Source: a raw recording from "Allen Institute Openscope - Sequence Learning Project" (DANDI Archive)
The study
Head-fixed mice on a running wheel passively watch three 2 s greyscale natural movie clips (A, B, C) while two-photon microscopy images four visual cortical areas at two depths each. It asks whether cortical neurons come to predict a learned sequence, and whether this is common to several areas.

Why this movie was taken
It is one excerpt of many, not chosen for its content, from the random-order block after 500 A-B-C repeats, about 60 min into a training session (one earlier training session on record). Awake male mouse 684475, 105 days, Cux2-CreERT2;Camk2a-tTA;Ai93; lateromedial visual cortex (LM), 170 µm deep. GCaMP6f in upper-layer excitatory neurons brightens when a cell fires. Left: fluorescence. Right: dF/F against each pixel's clip median, 0 to +39%, extra smoothing; decreases appear black. Flickering speckle is noise; the authors' cell segmentation failed here. 142 frames, 0-59.26 s, about 0.42 s apart, each averaging 4 raw frames; motion-corrected; 1.19 µm/pixel. Mean running speed 0 throughout. Stimuli change every 2 s; from -1.2 s: C A A B B C grey A C A B grey A C B grey C grey A B B C C B C grey B A A B C (last 58.8 s).

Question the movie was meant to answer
Does fluorescence in this LM field change during the clip, where and when, and is any change related to the clips or grey screen?

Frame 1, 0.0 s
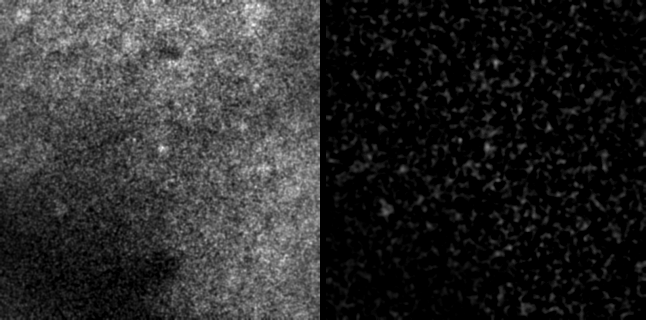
Excitatory neurons in the upper layers of LM, a higher visual area, receive input from V1 and other sources, and their cell bodies sit in a dense mesh of dendrites and axons. When a cell fires, calcium enters and GCaMP6f brightens within tens to hundreds of milliseconds, then fades over a few hundred milliseconds, so each averaged frame blurs single spikes but should still catch bursts. This mouse has seen A-B-C many times. Shuffling the clips separates responses to a clip's content from responses that depend on what preceded it, while grey removes the patterned input.

Clip C has been on for about 1.2 s and the mouse is still. The tissue shows mostly diffuse fluorescence, probably neuropil plus out-of-focus cells, with few distinct bodies. The broad dark region along one edge may be a vessel's shadow or weaker expression. No strong or coordinated firing is evident: dF/F is mostly speckle. Two compact structures, one near the centre and one beside the dark region, are bright in raw fluorescence and lie slightly above their own clip medians. They could be weakly active cells or processes, but one frame cannot separate that from noise or a small focus shift, nor tie it to clip C.

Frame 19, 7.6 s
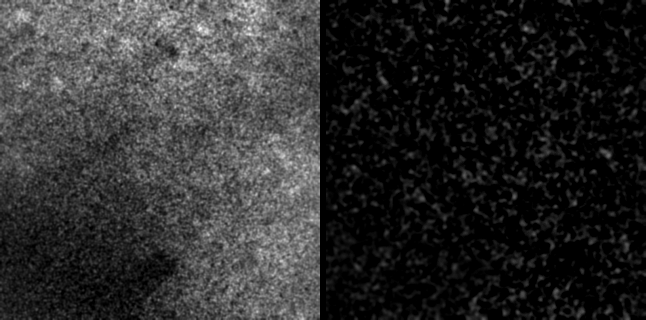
A few LM neurons fire strongly while the rest stay quiet, the sparse firing usual in upper-layer cortex, and some already follow clip A. A soma far from the dark region saturates dF/F at 1.7 and 2.1 s, about 1 s into the first A, drops, then saturates again in the same place at 3.8 and 4.2 s, at the same phase of the second. A weaker soma, between the small dark spot (probably a vessel) and the near margin, is active with it both times. The first A followed C and the second followed A, so neither order was required. All are near baseline by 5.0 s, just after B began, when a dimmer pair beside the dark region is active. At 6.3 s, late in B, a soma beside the vessel flashes; by 6.7 s it is fading and its neighbour toward the dark region is the brighter; by 7.6 s, in the repeated B, both are silent.

Such brief, compact rises fit bursts of spikes and GCaMP6f decay. Two repeats favour A's content over spontaneous firing, but chance is not excluded. Of the two faint structures at 0.0 s, the one beside the dark region rose moderately at 0.4 s, late in C, and was gone by 0.8 s, so it is probably a cell; the other did not develop a response.

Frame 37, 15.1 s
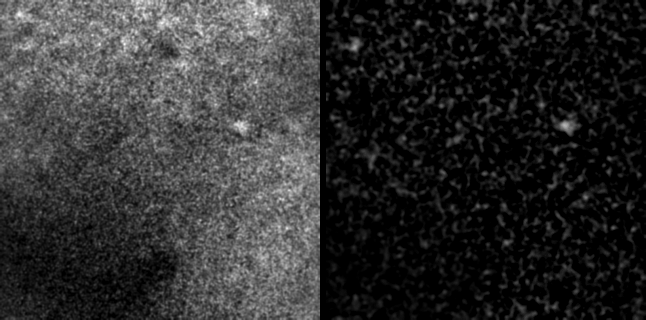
LM repeats its late-B firing when B itself is repeated, falls nearly silent in C and grey, then fires again in mid-A. At 8.0-8.4 s, 1.2-1.6 s into the second B, the vessel-side soma saturates where it did at 6.3 s, and its neighbour toward the dark region joins at 8.4 s. The first B followed A and this one followed B, so learned order was not needed. The neighbour is still bright at 8.8 s, just into C, but already fading, as clearing calcium would.

A dimmer soma beyond the vessel rises at 8.8-9.2 s and again, in the same place, at 15.1 s, both close to the onset of C, once after B and once after A. C's opening scene could drive it, but chance is not excluded. By 10.1 s only a weak spot inside the dark region is raised, in the place that brightened late in C at 0.4 s. In grey (10.8-12.8 s) no soma responds strongly, as expected without patterned input.

About 1.1 s into A (13.9 s) the soma far from the dark region saturates dF/F for the third A clip, in the same place, with weaker ones around it; all fade by 15.1 s. It has now followed C, A and grey, which favours A's content.

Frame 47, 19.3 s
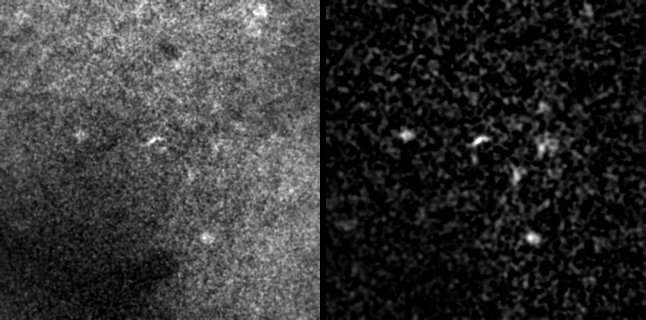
LM fires little through late C, more strongly in mid-A, then at several sites at once early in B. The candidate C cell beyond the small vessel is already near baseline at 15.6 s and stays quiet through A and into B, so its activity is brief and, so far, confined to the start of C. Late in C only a soma at the corner farthest from the dark region is moderately raised (15.6-16.0 s). The spot inside the dark region that rose late in two earlier C clips does not fire here.

About 0.9-1.3 s into A, the far soma rises strongly at 17.7 s and saturates at 18.1 s, with a short taper that may be a proximal dendrite. It is the same cell that fired in all three earlier A clips, and the weaker soma near the margin accompanies it again. It drops steeply by 18.5 s, as GCaMP6f should after a brief burst.

At 18.9 s, just as B begins, a soma beside the dark region fires. By 19.3 s it is joined by another near that region's edge, irregular patches, and a thin curved segment, probably a dendrite. The two somata occupy the places of the early-B pair seen at 5.0 s. Both of these B clips followed A, so they alone cannot separate B's content from learned order for this pair.

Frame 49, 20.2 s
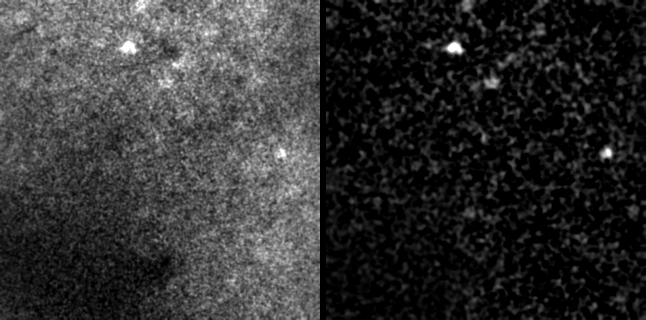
LM passes the activity from one small group of cells to another as B plays. The early-B pair, irregular patches and curved dendrite-like segment active at 19.3 s are almost all near baseline by 19.8 s, with only a diffuse remnant at one patch. That is fast but plausible for GCaMP6f after a brief burst, though a slight focus shift could have helped.

A compact probable soma at the margin opposite the dark region is already rising at 19.8 s and is brighter at 20.2 s, so it fires across both frames. By 20.2 s, 1.4 s into B, a soma beside the small vessel has gone from near baseline to saturated, and its neighbour toward the dark region begins to rise.

The vessel-side soma also flashed at 6.3 s and at 8.0-8.4 s, at nearly the same phase of B and in the same place, so it is very probably one cell tuned to a late scene in B. Those B clips followed A and B, and this one followed A, so the learned order is not required. The margin soma also fired at 6.3 s, alongside the vessel-side cell.

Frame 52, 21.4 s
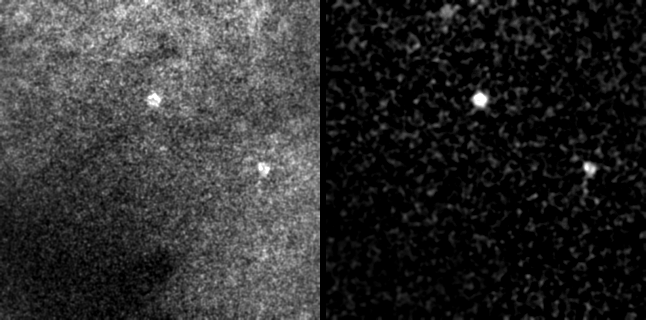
LM hands activity from one cell to another through the end of B and keeps doing so after B gives way to grey. The soma beside the small vessel fades steeply by 20.6 s, and the margin cell is back to baseline. The weakly raised site nearby saturates instead, with a dim patch beside it, and is itself near baseline by 21.0 s.

Two probable somata then fire in grey, in new places. One appears at 21.0 s and saturates by 21.4 s. The second emerges only at 21.4 s, with a faint thin tail that may be a dendrite. The vessel landmarks stay put, so these are not earlier cells displaced. The first cell's continued rise implies new spikes after the clip ended, not just decaying calcium.

This weakens my earlier expectation that grey keeps these cells quiet. An offset response to B, a response to the missing C, or spontaneous firing could each explain it, and one B-to-grey transition cannot choose.

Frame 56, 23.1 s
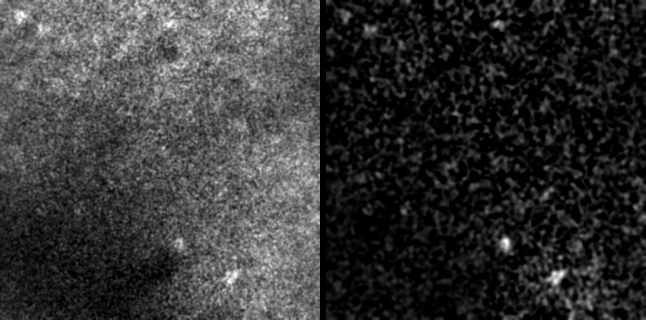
LM keeps passing activity between single cells through mid-grey, falls nearly silent as grey ends, then activates new sites as A begins. The two cells firing in grey at 21.4 s are fading by 21.9 s, the second almost to baseline. A third probable soma, far from the dark region and only faintly raised before, saturates about 1 s into grey and is dimmer by 22.3 s. Its late rise means new spiking well after B ended, so decaying calcium cannot explain it. A delayed offset response, a response to the missing C, or spontaneous firing all remain possible.

By 22.7 s no site is strongly active. At 23.1 s, about 0.3 s into A, a compact spot at the dark region's edge and an irregular patch nearby brighten, probably a soma and soma or dendrites. The timing fits returning visual drive. Background dF/F also rises modestly, perhaps from neuropil input, but the vessel's sharper outline allows a small focus shift.

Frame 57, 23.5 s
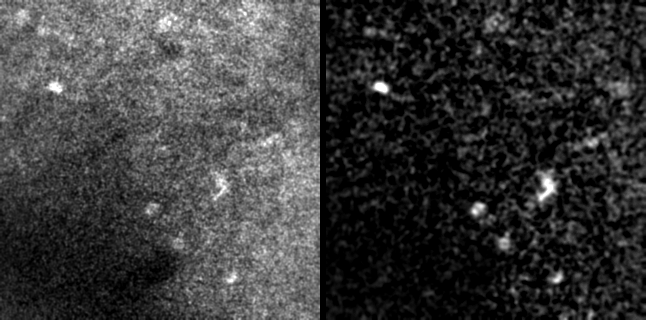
LM recruits more neurons as clip A proceeds, about 0.7 s after it replaced grey, while the first responders are already fading. A soma between the small vessel and the near margin goes from undetectable to saturated dF/F within one frame, which fits a burst of spikes. A second compact probable soma appears along the dark region's edge. Farther into the tissue, a bent, branched structure lights up strongly. Its shape suggests a dendrite, perhaps with part of its soma, filled with calcium. A weaker oblique streak nearby is probably another process.

The two sites active at 23.1 s remain visible but dimmer, the irregular one shrinking to a compact spot. Rising and falling sites side by side, with the vessel in place, argue against focus drift alone.

The soma near the margin also fired 0.9-1.1 s into all four earlier A clips, in the same place, after C, A, grey and C. That recurrence favours A's scenes over a general onset response to patterned input after grey. The bent structure has not fired before in this clip, so it could reflect the return of patterned input, or chance.

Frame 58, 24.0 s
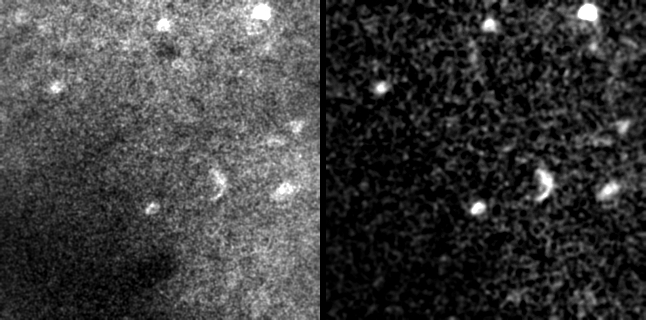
LM reaches its broadest activity seen in A so far, about 1.2 s into the clip, as new neurons fire and the earliest responders fall silent. The strongest is a large soma at the corner farthest from the dark region, which goes from baseline to saturated dF/F within one frame, as a burst of spikes would. A soma beside the small vessel, only faintly raised before, also fires strongly, and two probable somata light up deeper in the bright tissue. The two sites that led at 23.1 s are now at baseline.

The cell along the dark region's edge and the bent process stay bright, so they probably kept spiking. The process now forms a smoother crescent, either from calcium in more of the dendrite or a slight focus shift.

One of the two deeper somata lies within about 2 µm of the far soma that fired about 1 s into all four earlier A clips, so it is probably that cell, here weaker and elongated. The soma near the margin is also still bright. The same cells have now fired in mid-A after C, A, grey, C and grey, which favours A's content over learned order. The corner soma fired late in A at 2.1 and 4.2 s too, so firing more than a second after onset is not just a grey-to-pattern response.

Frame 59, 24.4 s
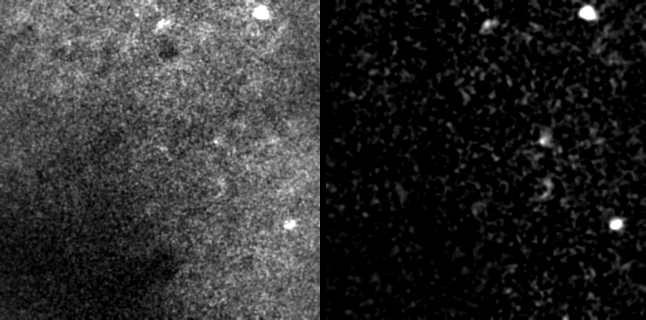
LM narrows from its broad mid-A activity to a few cells about 1.6 s into the clip, while the tissue's set of active neurons keeps turning over. The compact cells near the dark region and the two probable somata deeper in the bright tissue fall to or near baseline. The soma beside the small vessel and the crescent-shaped process dim in place, as expected when spiking stops and calcium clears.

The large corner soma stays saturated, so it either kept spiking or is still decaying from a burst strong enough to exceed the display ceiling. Another soma, absent at 24.0 s, now saturates; it lies well away from the nearest fading cell and the vessel has not moved, so it is a newly firing neuron. A weaker site also appears beyond the crescent.

Background dF/F drops too, perhaps from less neuropil input, though a small focus shift could exaggerate the fading. The turnover suits neurons tuned to successive scenes of A. An earlier A supports that: at 18.1-18.5 s the corner soma and then the newly firing one were raised, more weakly, at similar phases.

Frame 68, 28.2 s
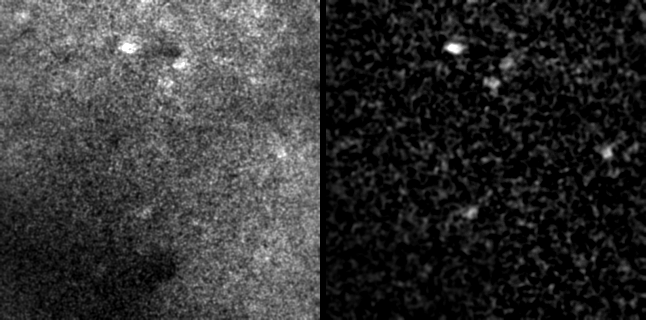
LM falls nearly silent as A gives way to C, then reactivates in sequence during B. By 25.2 s, 0.4 s into C, the corner soma is weakly raised, presumably clearing calcium, and no site fires strongly in C. The clearest is a dim compact cell inside the dark region at 26.1-26.5 s, in the place that also rose late in C at 0.4 and 10.1 s, so it may prefer a late scene of C. The candidate C-onset cell stays silent here, which weakens it.

At 26.9 s, just into B, a soma beyond the small vessel saturates and is at baseline by 27.3 s, when the soma at the dark region's edge, one of the early-B pair, fires strongly. At 27.7 s two sites deeper in the bright tissue are weakly raised, and one persists to 28.2 s. By then, 1.4 s into B, the vessel-side soma saturates, with two weaker sites near the vessel, one of them its usual neighbour toward the dark region.

The vessel-side soma has now fired in the same place at this phase of all four B clips, after A, B, A and C. B's late scene therefore explains it better than learned order.

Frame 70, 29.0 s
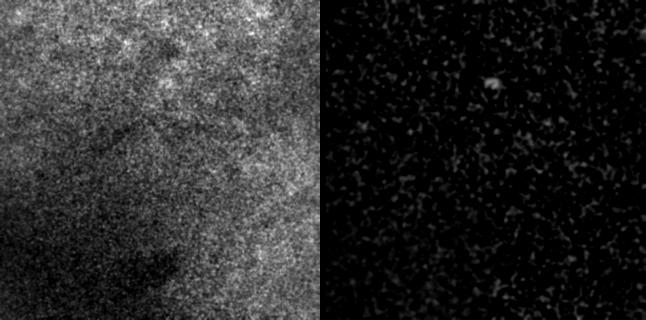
LM hands activity between neighbouring neurons as B ends, then falls nearly silent as grey begins. At 28.6 s, 1.8 s into B, the vessel-side soma dims while its weak neighbour toward the dark region saturates, so that cell fires a burst. A short stub on it is probably a proximal dendrite, and a dim patch appears nearby. The other weak site, just across the vessel, is already gone, and the cells farther away are fading.

The same hand-off, in the same two places about 60 µm apart, closed the three earlier B clips: the neighbour was brightest at 6.7, 8.4 and 20.6 s, as the vessel-side soma had peaked or was fading. Those B clips followed A, B and A, and this one followed C, so the repeated order supports tuning to successive late scenes of B over learned order.

By 29.0 s, 0.2 s into grey, only a residue of the burst remains, probably clearing calcium. No grey-firing soma has appeared, but those at 21.0-21.4 s rose slightly later in grey, so this is too early to judge an offset response. Background dF/F also falls, perhaps from less neuropil input, though a slight focus shift is possible.

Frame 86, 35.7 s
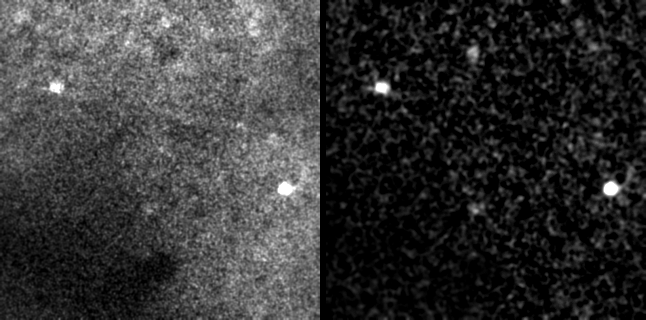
LM stays nearly silent through grey and clip C, fires sparsely in the next grey, then responds more strongly in A. The grey that began at 28.8 s passes without any strongly firing soma. C adds only faint, diffuse rises at 31.1 s and, at 32.4 s, one moderately active compact cell inside the dark region. It is where a cell rose late in C at 0.4, 10.1 and 26.1 s, so one neuron probably prefers C's late scene.

At 33.6 s, 0.8 s into grey, a single soma fires strongly, and it is back to baseline by 34.5 s. It lies where one of the two grey-firing somata stood at 21.4 s, so the same cell very probably fired again in grey, this time after C rather than B. It stayed silent in the two other grey periods, so delayed offset, expectation and spontaneous spiking all remain possible.

By 35.7 s, 0.9 s into A, two distant somata saturate and two sites are weakly raised, one beside the small vessel. The two bright cells are the far soma and the soma near the margin that have fired in every A clip so far, the sixth now, which strongly supports tuning to A's content. Background dF/F rises too, probably from neuropil input, although focus may contribute.

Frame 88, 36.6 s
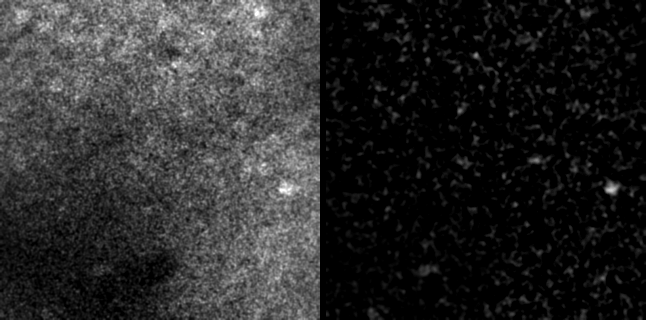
LM's mid-A firing winds down one cell at a time, so these neurons differ in how long they stay active. Of the two saturated somata, the one near the margin is back to baseline by 36.1 s, 1.3 s into A, a steep fall for GCaMP6f after a brief burst. The far soma remains saturated with a short stub, probably a proximal dendrite, then dims by 36.6 s. It probably kept spiking longer, as in earlier A clips, though a large calcium load could also outlast the display ceiling.

Meanwhile, the soma in the corner farthest from the dark region fires at 36.1 s and is faint by 36.6 s. It fired in the same place at 24.0 s, 1.2 s into the previous A, so this is very probably the same cell responding again, more weakly. Both A clips followed grey, but it was also raised late in A clips that followed C and A (2.1, 4.2 and 18.1 s), so timing after grey does not explain it. It is less selective than the far soma, because it also rose in C at 15.6 and 32.4 s.

The weak vessel-side site, still raised at 36.1 s, fades by 36.6 s.

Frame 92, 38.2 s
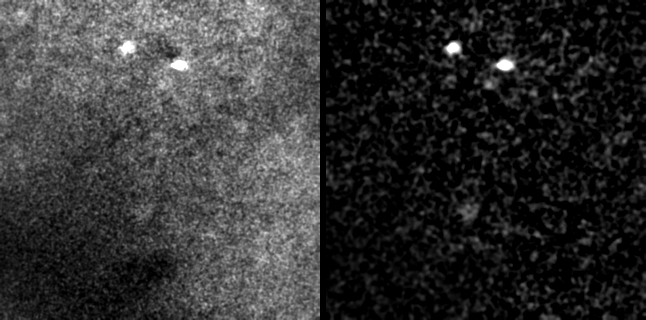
LM passes from the end of A through a thinly active stretch of B to an abrupt, strong burst. The last mid-A soma is gone by 37.0 s, when a compact cell beside the dark region fires moderately, 0.2 s into B, and has largely faded by the next frame. It is in the place of the early-B cell at 5.0, 7.1 and 18.9 s. At 37.4 s its weaker partner at that region's edge and several irregular patches rise, and at 37.8 s, 1.0 s into B, no site stands out.

By 38.2 s, 1.4 s into B, the soma beside the small vessel and another just across it have both gone from near baseline to saturated, with the usual neighbour toward the dark region starting to rise and a dim, diffuse patch farther off.

The vessel-side soma has now fired at this phase in all five B clips, after A, B, A, C and A, which strengthens tuning to B's late scene. Its partner across the vessel is different: it was weak at 28.2 s and not clearly active in the three earlier B clips, so its response varies from trial to trial. It is not the cell that saturated at 28.6 s, which lies nearer the dark region.

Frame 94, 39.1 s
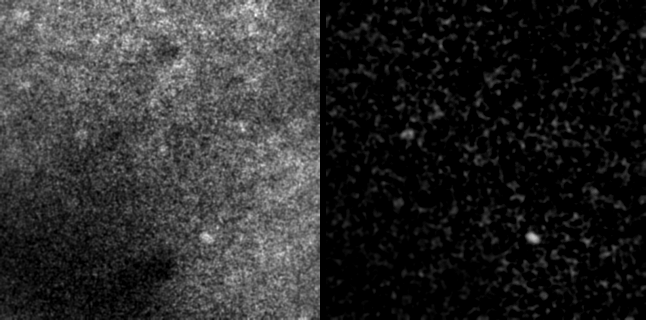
LM hands activity from one late-B cell group to a neighbour, then resets to sparse firing as B starts again. At 38.7 s, 1.9 s into the first B, the vessel-side soma has dropped steeply and the soma across the vessel is dimmer but still raised. The weak neighbour of the vessel-side soma, on its side toward the dark region, has meanwhile brightened strongly, so it fired new spikes while the others' calcium cleared. This is the same neighbour that peaked at 6.7, 8.4, 20.6 and 28.6 s, so the sequence from vessel-side soma to neighbour has now closed five B clips. It recurs after A, B and C, which supports tuning to successive late scenes.

By 39.1 s, 0.3 s into the repeat, that group is silent. A compact cell beside the dark region fires moderately, with one weak site along that region's edge. Both occupy the places of the early-B pair, and the first fired 0.2 s into the previous B. Here B follows B and there it followed A, so B's opening scene probably drives them whichever clip precedes it.

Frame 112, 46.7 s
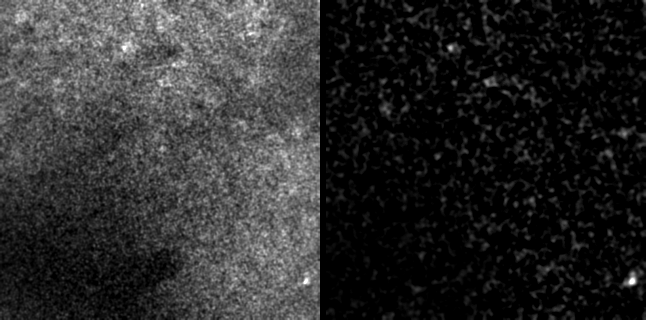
LM repeats B-related activity in matching positions, with less firing during two C clips between. At 40.3 s, 1.5 s into B, the vessel-side soma is moderately raised while its neighbour toward the dark region is already the brighter, so the hand-off comes slightly early. In the next B the vessel-side soma saturates at 46.2 s, 1.4 s in. By 46.7 s it is faint, and the neighbour rises only weakly.

At 45.0-45.4 s, 0.2-0.6 s into that B, the two early-B cells brighten again in the same places, joined by a soma deeper in the bright tissue and weaker sites. The earlier B followed B and this one C, which favours B's content over learned order.

C leaves the field quiet early on, then the cell inside the dark region fires at 42.4 s and again at 44.1 s, late in each C, as at 0.4, 10.1, 26.1 and 32.4 s. The corner soma, also an A responder, fires strongly at 44.6 s as the second C ends. A compact margin cell rises at 42.9 s, just into C, and strongly at 46.2-46.7 s, before the next C begins, so C's onset cannot explain both.

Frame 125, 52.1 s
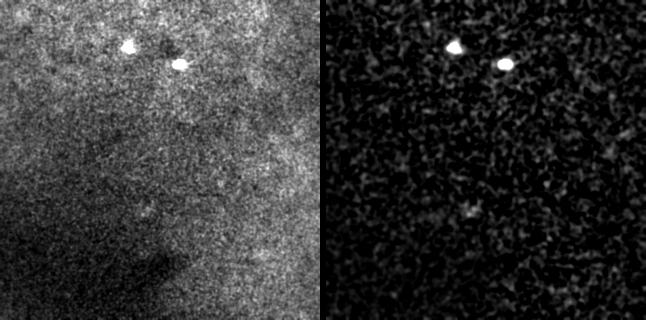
LM again fires its late-B cells, this time after grey. At 52.1 s, 1.3 s into B, the soma beside the small vessel and the one across it go from no clear signal to saturated within one frame, with a weaker site at the dark region's margin. The vessel-side soma has now fired near this phase in eight B clips, after A, B, C and grey, so B's content, not learned order, best explains it. The soma across the vessel fired strongly only here and at 38.2 s. Early B (51.3 s) brings the edge cell of the early-B pair and weak patches, but its partner beside the dark region is silent.

During C the margin cell is silent by 47.5 s. At 48.3 s the cell inside the dark region lights again, dimly; it has now fired in seven of eight late C phases.

At 49.6 s, 0.8 s into grey, a lone soma with a probable dendritic stub fires strongly. It is in the same place as the grey-firing soma at 21.4 and 33.6 s, so one cell very probably fired in three of five grey periods, after B, C and C. By 50.4 s a faint oblique streak elsewhere, perhaps a process, stands out. An offset or anticipatory response, or spontaneous spiking, remains possible.

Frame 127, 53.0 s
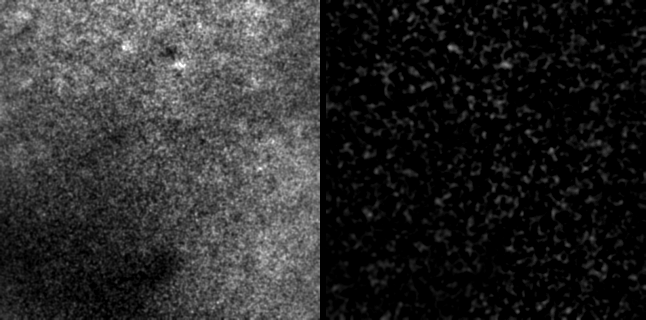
LM again ends B by handing activity from the late-B pair to a neighbour, then falls nearly silent as A replaces B. At 52.5 s, 1.7 s into B, the vessel-side soma is still almost as bright as before, while its partner across the vessel dims a little more as calcium clears. The neighbour toward the dark region rises from weak to a moderate level, so it probably fired new spikes, while a compact probable soma at the margin far from the dark region brightens and a faint site appears between them. That margin soma also fired late in the B clips at 6.3, 20.2, 28.2 and 46.2 s.

The follower is the same cell that rose at 38.7 s, when B came after A; here B followed grey. The repeated order supports tuning to successive late scenes of B, although here the leader had not yet faded when the follower rose.

By 53.0 s, 0.2 s into A, only a weak residue of the original pair remains, and no new cell fires. One frame this soon after onset cannot show A's response. The follower's fall within one frame is steep, and the lower background dF/F allows a small focus shift.

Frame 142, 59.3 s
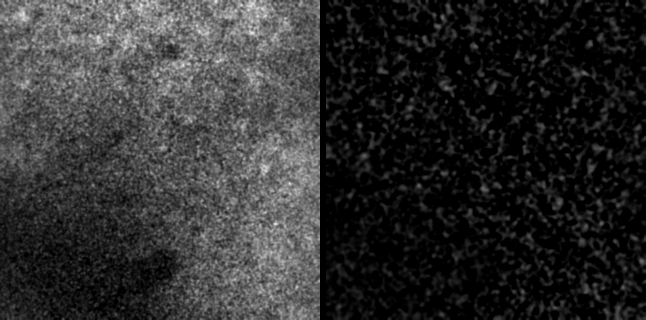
LM again fires by clip phase: strongly in mid-A, with a smaller group early in B, the vessel group late in B, and silence early in C. At 53.8 s, 1.0 s into A, the far soma saturates, with a taper that is probably a proximal dendrite, and three sites rise weakly. All are near baseline by 55.1 s. At 55.9 s, 1.1 s into the repeated A, the far soma saturates again in the same place, and it is fading by 56.3 s. It has now fired in all eight A clips, whether A followed C, A, grey or B, so A's content explains it best. The soma near the margin is weak in the first of these and fails in the repeat. The corner soma saturates at 55.9-56.3 s, displaced from the weak site there at 53.8 s.

At 57.2 s, 0.4 s into B, the early-B pair fires at and beside the dark region's edge, again in the same places. At 58.4 s, 1.6 s in, the vessel-side soma rises weakly while its neighbour toward the dark region saturates; the neighbour is still bright at 58.8 s, as C begins. This is the ninth B clip in which both have fired. At 59.3 s, 0.5 s into C, no cell fires.

